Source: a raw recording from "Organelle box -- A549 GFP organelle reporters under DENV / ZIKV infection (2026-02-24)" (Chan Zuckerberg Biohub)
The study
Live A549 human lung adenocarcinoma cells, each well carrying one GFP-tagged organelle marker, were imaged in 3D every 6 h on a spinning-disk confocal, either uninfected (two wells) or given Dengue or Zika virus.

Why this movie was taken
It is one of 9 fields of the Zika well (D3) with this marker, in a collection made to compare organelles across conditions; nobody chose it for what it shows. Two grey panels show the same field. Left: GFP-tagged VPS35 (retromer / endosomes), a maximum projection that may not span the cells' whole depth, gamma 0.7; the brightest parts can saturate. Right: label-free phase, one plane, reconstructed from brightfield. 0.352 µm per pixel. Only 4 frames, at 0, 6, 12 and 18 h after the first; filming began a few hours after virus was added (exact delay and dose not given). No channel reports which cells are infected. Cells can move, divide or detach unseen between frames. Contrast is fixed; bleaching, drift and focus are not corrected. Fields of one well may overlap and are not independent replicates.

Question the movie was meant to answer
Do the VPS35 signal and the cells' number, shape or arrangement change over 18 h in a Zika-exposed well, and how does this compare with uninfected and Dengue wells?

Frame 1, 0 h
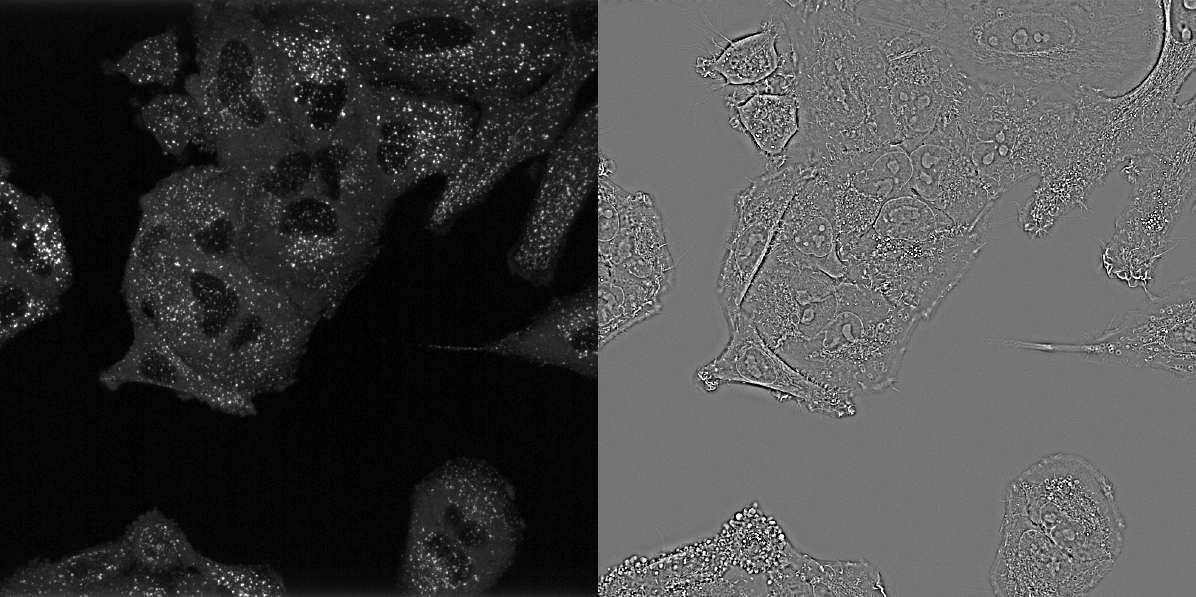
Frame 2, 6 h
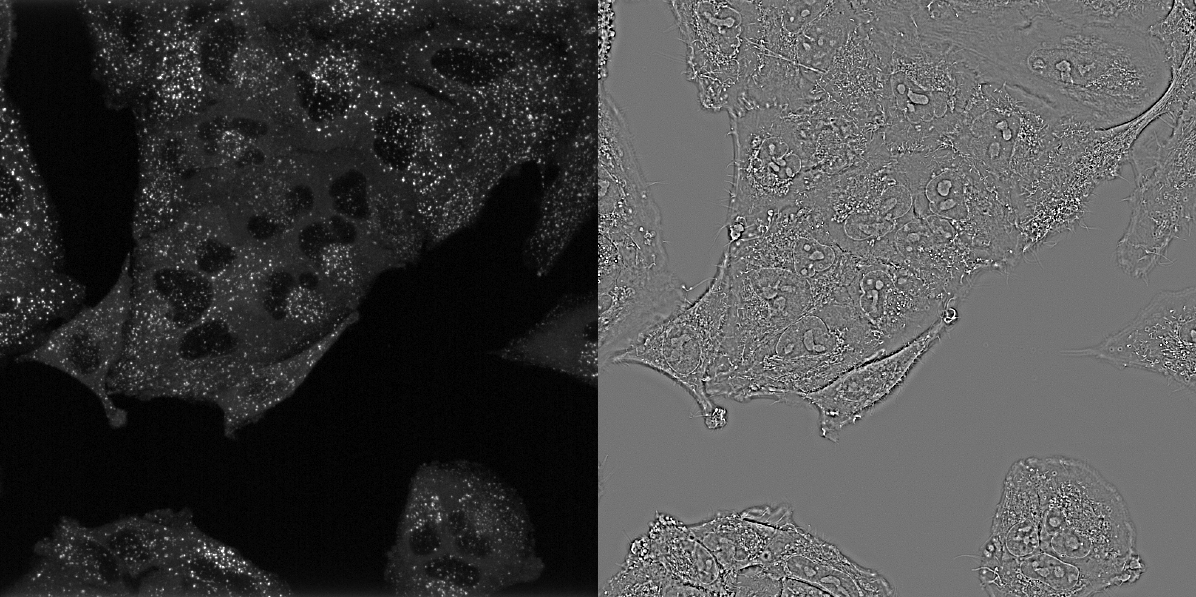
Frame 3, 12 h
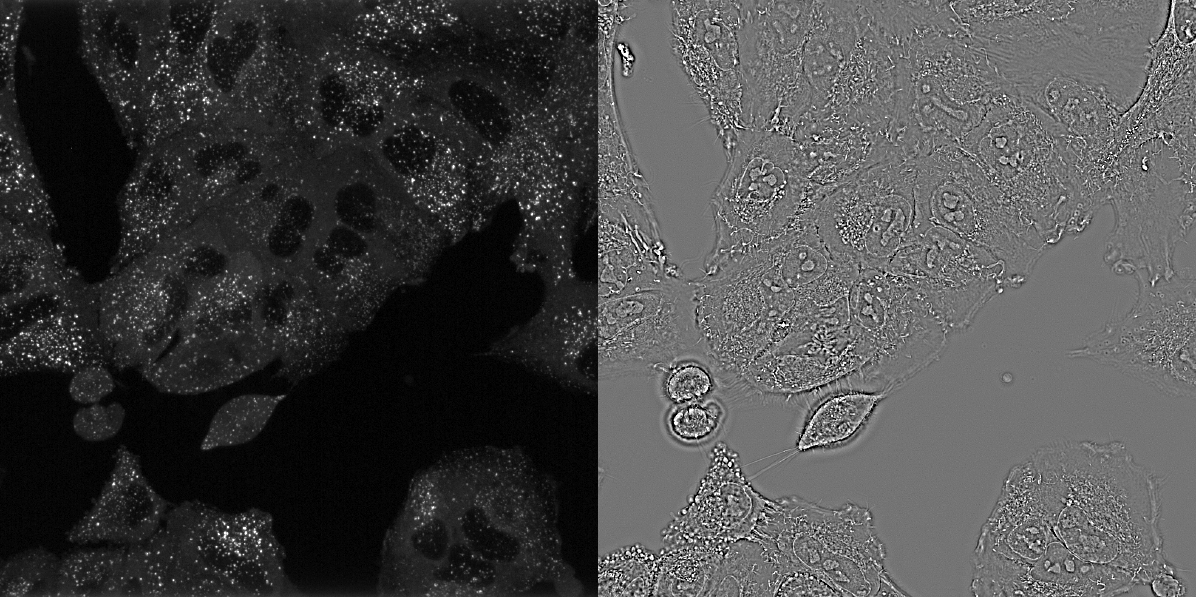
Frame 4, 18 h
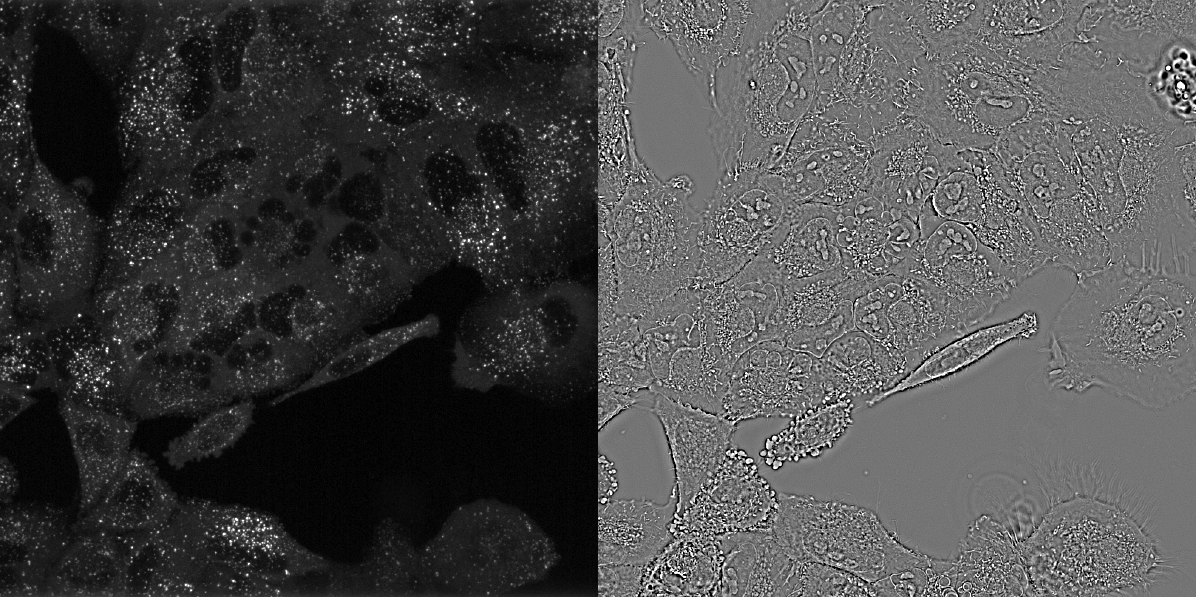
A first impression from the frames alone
A patch of neighbouring cells ends with nuclei in many rounded lobes or pieces. Frames: VPS35-poor profiles are mostly single ovals at 0 h. Small separate-looking lobes are present in the central cells by 6 h, and by 18 h several neighbours hold clusters of rounded lobes, with nucleolus-like bodies in many. The affected cells adjoin one another, while many peripheral cells keep simple oval nuclei. Inference: local grouping could reflect a shared lineage, local spread of infection, fusion, or crowding of cells that were already abnormal. Known: Zika causes mitotic errors in neural progenitors, but A549 cells are aneuploid and can have lobed nuclei without virus. My notes saw no equally clear cluster in the two uninfected fields, but that comparison was unblinded.

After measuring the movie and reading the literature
More many-lobed nuclei in a Zika-exposed well
After 18 hours, 37 of 115 scored nuclei in three fields of one Zika-exposed well had several lobes or pieces, against 3 of 67 in two uninfected wells, perhaps because the virus's known factory beside the nucleus presses on it, which was not tested.

Three things that the causal claim needs cannot be tested here: which cells are infected, whether the zone beside the nucleus is viral, and whether nuclei change without dividing. What follows separates the seen from the inferred.

Seen. In the main Zika field mostly oval or notched nuclei at 0 h give way to rings and chains of rounded lobes by 18 h. Larger lobes have rims and nucleolus-like bodies in phase, so they are nuclear. In shuffled tiles, multilobed nuclei went from 5/69 to 37/115 across three fields of one Zika well, and were 1/43 and 3/67 in two uninfected wells. The scoring was partly blind. Field 7, unseen beforehand, still gave 11/45 (p=0.003), and removing four recognised tiles left 17/74. These p values ignore shared wells. The lobed nuclei group in the main field (p=0.004, rough coordinates), but fill field 6.

Could the display make it? A maximum projection can hide thin bridges, so 'separate pieces' may be joined lobes, and bright puncta can cut into a profile. Six-hour sampling hides divisions. The uninfected movies were processed identically, so the difference in counts is not explained by projection alone. Saturation is 0.05-0.06% of pixels.

Against the reading. Dengue, 8/43, cannot be told from Zika (p=0.11). Field 6 and the Dengue field are denser than controls, although the main field is not. Automatic segmentation was contaminated and its small-object count did not separate conditions. Of six hand-picked sequences, two show three nuclei going from smooth to lobed with neighbours kept; one was lobed already at 0 h and three could not be followed. About 24 of 29 multilobed nuclei curve around a VPS35-speckled zone, but uninfected cells also gather VPS35 beside the nucleus.

Inferred. The nearest paper reports that Zika's juxtanuclear compartment gives a concave, bean-shaped nucleus by 24 h in SNB19 cells; in A549 cells Zika vesicles cluster at the same place. Moulding of the interphase nucleus is therefore the most likely cause, at about 0.55. Faulty mitosis, about 0.25, remains the better candidate for rosettes of small pieces, and a well or crowding effect about 0.15.

What is left as new is the degree: many lobes, live, in A549 cells, in one well. The record reports nothing on it. NS3 and lamin stains with histone imaging every few minutes, in replicate wells, would decide.

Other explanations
1. Faulty mitosis with multi-micronucleation, about 0.25; the better candidate for rosettes of many small pieces. For: separate-looking pieces with nucleoli, rounded cells at 12 h in the main movie, scored Zika nuclei rise 69 to 115, and no rosette could be traced from an interphase nucleus (0 traced). Against: three nuclei in two sequences bend with neighbours kept. Reported ZIKV mitoses in SNB19 cells were few and looked normal. Not excluded.
2. Well, clone or crowding effect without infection, about 0.15. For: one Zika well; field 6 and Dengue denser; local grouping in the main field (p=0.004) also fits a clone. Against: main field at near-control density has 6/29 vs 3/67; all three Zika fields start at 6-10%.
3. Apoptosis, fusion or vacuoles, about 0.05 together. Against: cells flat and attached; lobes smaller than nuclei; phase rims and nucleoli.

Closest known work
Nearest: PMC8699624 (opened, passages): ZIKV in fixed SNB19 cells forms a toroidal or spherical viroplasm beside the nucleus in 23% of infected cells at 12 h, 79% at 24 h; nucleus 'typically distorted into a concave bean-like shape'; DENV slower. Same: virus, timing, place, nuclear distortion. Different: cell line, bean shape. Left as new: many lobes or pieces, live, in A549 cells, with a count.
PMC13288479 (opened, passages): ZIKV and WNV vesicles cluster on one side of A549 nuclei at the MTOC; no nuclear-shape result in the passages returned (search words failed elsewhere).
PMC13517270 (opened): toroidal ZIKV compartment; NS3 makes a similar one.
PMC5915449 (opened): perinuclear ZIKV factories in Vero cells; nuclear fragmentation by 72 h as cytopathic effect.
PMC10766649 (opened): SUN2 in ZIKV/DENV replication; no nuclear-shape match.
PMC5303270 (opened, no match) and PMC9093132 (abstract only): ZIKV centrosome, spindle and mitotic defects, the rival.

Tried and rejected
Automatic counting of small dark objects: no separation of conditions; includes gaps. Following the main-movie cells: positions shift and the lower group is out of focus at 12 h, so 0 of these could be traced securely. Field 7 rosette: origin not traceable. Zika stronger than Dengue: dropped (p=0.11). Specificity of the juxtanuclear zone: no matched null, not claimed. Vacuoles rejected for larger lobes only.

